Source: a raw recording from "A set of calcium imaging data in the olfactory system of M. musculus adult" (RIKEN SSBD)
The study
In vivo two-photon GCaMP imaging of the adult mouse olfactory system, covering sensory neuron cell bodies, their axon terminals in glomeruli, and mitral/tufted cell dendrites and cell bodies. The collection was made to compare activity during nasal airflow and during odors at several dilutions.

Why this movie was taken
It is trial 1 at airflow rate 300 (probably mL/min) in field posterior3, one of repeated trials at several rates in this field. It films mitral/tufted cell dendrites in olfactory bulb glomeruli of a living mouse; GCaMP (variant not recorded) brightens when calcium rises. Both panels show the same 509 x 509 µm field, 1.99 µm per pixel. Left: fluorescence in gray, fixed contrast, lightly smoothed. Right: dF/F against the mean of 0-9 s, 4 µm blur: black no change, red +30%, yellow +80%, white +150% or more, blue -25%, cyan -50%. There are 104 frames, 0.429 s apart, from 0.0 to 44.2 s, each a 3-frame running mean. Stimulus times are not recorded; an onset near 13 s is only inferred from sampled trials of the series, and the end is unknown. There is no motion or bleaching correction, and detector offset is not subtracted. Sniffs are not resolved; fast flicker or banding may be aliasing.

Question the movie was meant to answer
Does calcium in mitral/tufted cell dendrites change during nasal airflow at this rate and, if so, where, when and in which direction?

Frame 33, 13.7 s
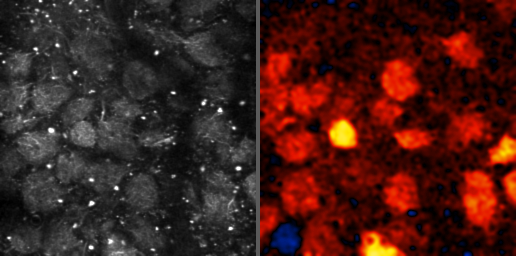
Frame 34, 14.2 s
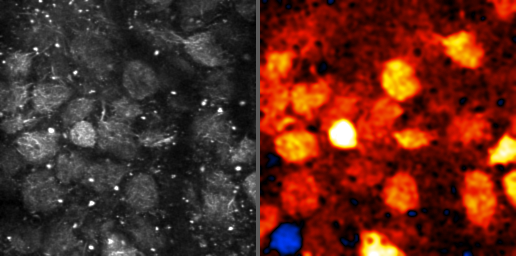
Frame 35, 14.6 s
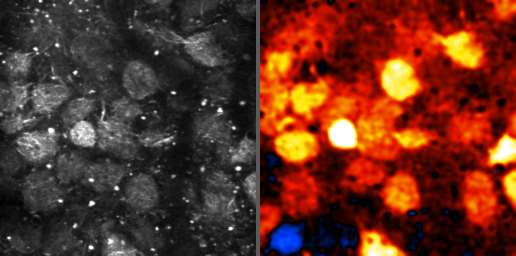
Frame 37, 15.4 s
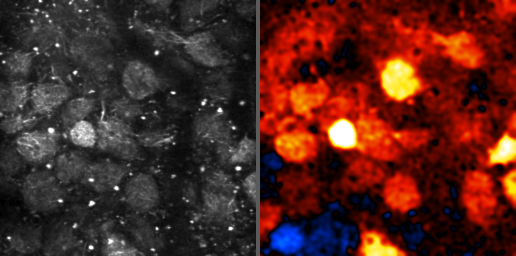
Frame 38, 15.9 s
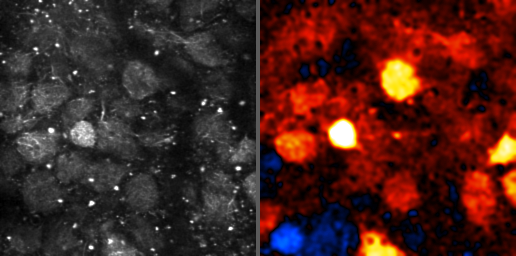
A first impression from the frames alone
One glomerulus is held at a calcium floor throughout the inferred airflow, then overshoots for several seconds. Seen: this tuft falls as most others rise. It stays near -25% with almost none of its earlier fluctuation until about 24.5 s, crosses baseline near 27 s, and peaks near +30% around 32.6 s, about 8 s after the driven tufts fell together. My notes record the same suppression and overshoot in repeats. Established: short-axon and periglomerular cells inhibit tufts and sensory terminals, and GCaMP shows inhibition only as loss of ongoing calcium. Inference: the flat floor suggests its ongoing drive was almost switched off. The overshoot is too slow for membrane rebound alone. Presynaptic disinhibition, recovery of sensory terminals from depression, or mechanically reduced firing of that receptor's sensory neurons could explain it.

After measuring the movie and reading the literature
Nasal airflow silences one smell-relay cluster, then overshoot
In six of six recordings of one field in a mouse's olfactory bulb, one glomerulus (a cluster of relay-cell dendrites) fell to the same flat, low calcium level during presumed nasal airflow and then ran 14-31% above its usual level once the flow had presumably stopped.

First, what could not be tested: there are no zero-flow trials, no presynaptic or glutamate signal, no drug and no recorded stimulus times, so the cause is open. Everything concerns one glomerulus in one field, probably one animal.

What is seen is robust. Before onset this lower-left tuft of mitral/tufted dendrites wanders slowly (SD 6-8%), independently of six other tufts (|r| at most 0.09). At about 13 s it falls while driven tufts rise, is flat by about 15 s, leaves the floor at 24.0-24.9 s, crosses baseline at 27.5-29.6 s and averages 14-31% above it at 30-36 s. This holds in six of six trials: four at rate 300, one at 200, one at 50. No other of 206 grid squares reaches its depth in any trial. Its overshoot is among the top few at rate 300 (0-4 squares equal it), but at rate 50 fifteen do, so there it is not special. It is still 6-14% high at 40-44 s. The 32.6 s peak is one fluctuation; repeats peak between 29.6 and 33.0 s.

Two measurements go beyond the first reader. The floor has nearly the same raw brightness in every trial (26.4-27.5) although starting levels range from 38 to 43, and its variation is at noise level. Running averages do not explain this: with non-overlapping frames the floor is still 5-9 times steadier than baseline. That is what complete removal of a variable drive should look like, but saturating inhibition would match too. Second, in the single rate-50 trial the field mean is at or below baseline from 18 s, yet the tuft stays down until 24.0 s, and two other tufts settle on flat floors. This weakens inhibition by visible neighbours but does not exclude it: 7 of 206 squares remain above +20%.

I favour lost excitatory drive (about 55%) over lateral inhibition (about 30%), chiefly because suppressed mitral/tufted glomeruli imaged with odours nearly always lost glutamate input too (PMC8059884), and because basal glomerular activity depends on sensory spiking and airflow (PMC13116878). The overshoot is too long for membrane rebound alone; recovered terminals or presynaptic disinhibition would fit, and nothing here separates them. Across the field, deeper suppression did not predict a larger overshoot, so no general rule follows.

The likely source, Iwata et al. 2017, could not be read; the files are named for a Fig. 1E that may plot this. Suppressed glomeruli are well known with odours (PMC11908152). What I did not find in print is the fixed floor under odour-free airflow with a long overshoot: a repeatable new case of a known kind.

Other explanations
1. Inhibition from other glomeruli (short-axon, periglomerular or granule cells), about 30%. For: fast onset with field excitation; odour suppression grows with excitation in subsets of M/T glomeruli (PMC11908152); some excitation persists even at rate 50. Against: nearly the same floor and duration with far less visible excitation, but from a single rate-50 trial; glutamate data.
2. The air stream removes ambient or body odour driving this receptor, about 10% as the main cause (a peripheral variant of the favoured account). For: little dependence on rate, slow return. Against: ambient odour contributed little to basal activity in PMC13116878; air composition unknown.
3. Movement, focus, bleaching, clipping or averaging, under 3%. Against: 6 of 6, registration, ROI shifts. The 3-frame running mean and display smoothing apply equally to baseline and floor; with non-overlapping frames the floor SD is 0.008-0.011 against 0.055-0.073 before, so averaging did not make the flatness. Clipped offset alters depth, not flatness, sign or order.
4. Overshoot as a field-wide rise: partly. The median square is +0.4 to +6.2% at 30-36 s; this tuft exceeds it by 21-29% at rate 300, 13.5% at 200 and 11% at 50. At rate 50 the adjacent tuft also rises late (1.27 of baseline) and may leak in. Overshoot as membrane rebound alone: unlikely, given its duration of many seconds.

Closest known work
Nearest opened: PMC8059884 (passages), glutamate and calcium in M/T glomeruli; suppressive calcium responses nearly always accompanied by reduced glutamate. Same: suppression below baseline in M/T glomeruli. Differs: odours; the passages seen describe no floor fixed across trials and no long overshoot.
PMC11908152 (passages): M/T glomeruli suppressed by odour, often more at higher concentration. Same: stable glomerulus-specific suppression. Differs: odour; here depth hardly changes with flow rate (one trial each at 50 and 200).
PMC13116878 (passages): basal glomerular activity is glomerulus-specific and depends on airflow and sensory spiking. Differs: plugging the nose lowers it; here added flow lowers one tuft.
PMC3027679 (passages): flow rate changes spontaneous M/T firing patterns in rat; single units, no glomerular imaging.
Iwata 2017: not opened.
Left as new, if the source does not plot it: the fixed flat floor under odour-free airflow in one glomerulus and the long overshoot after it.

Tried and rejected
Are fluctuating glomeruli in general the suppressed ones? Weak at rate 50 (Spearman -0.23, 211 squares, neighbours not independent), absent at 300/200 (0.02). Does deeper suppression predict overshoot across the field? No, slightly opposite (rho 0.16). So floor-plus-overshoot is a property of this tuft, not a field rule. Are the fluctuations shared? No, |r| at most 0.09. Neighbour LLn: also suppressed at rate 300 (-13 to -17%) but no overshoot there. Fixed 8 s delay: rejected (29.6-33.0 s). Excitation fully over at rate 50 before the floor ends: rejected, 7 of 206 squares remain above +20%. Full return to baseline by the end: rejected, +6 to +14% at 40-44 s. Motion, ROI placement, clipping, repeated frames, running mean: none explains it.

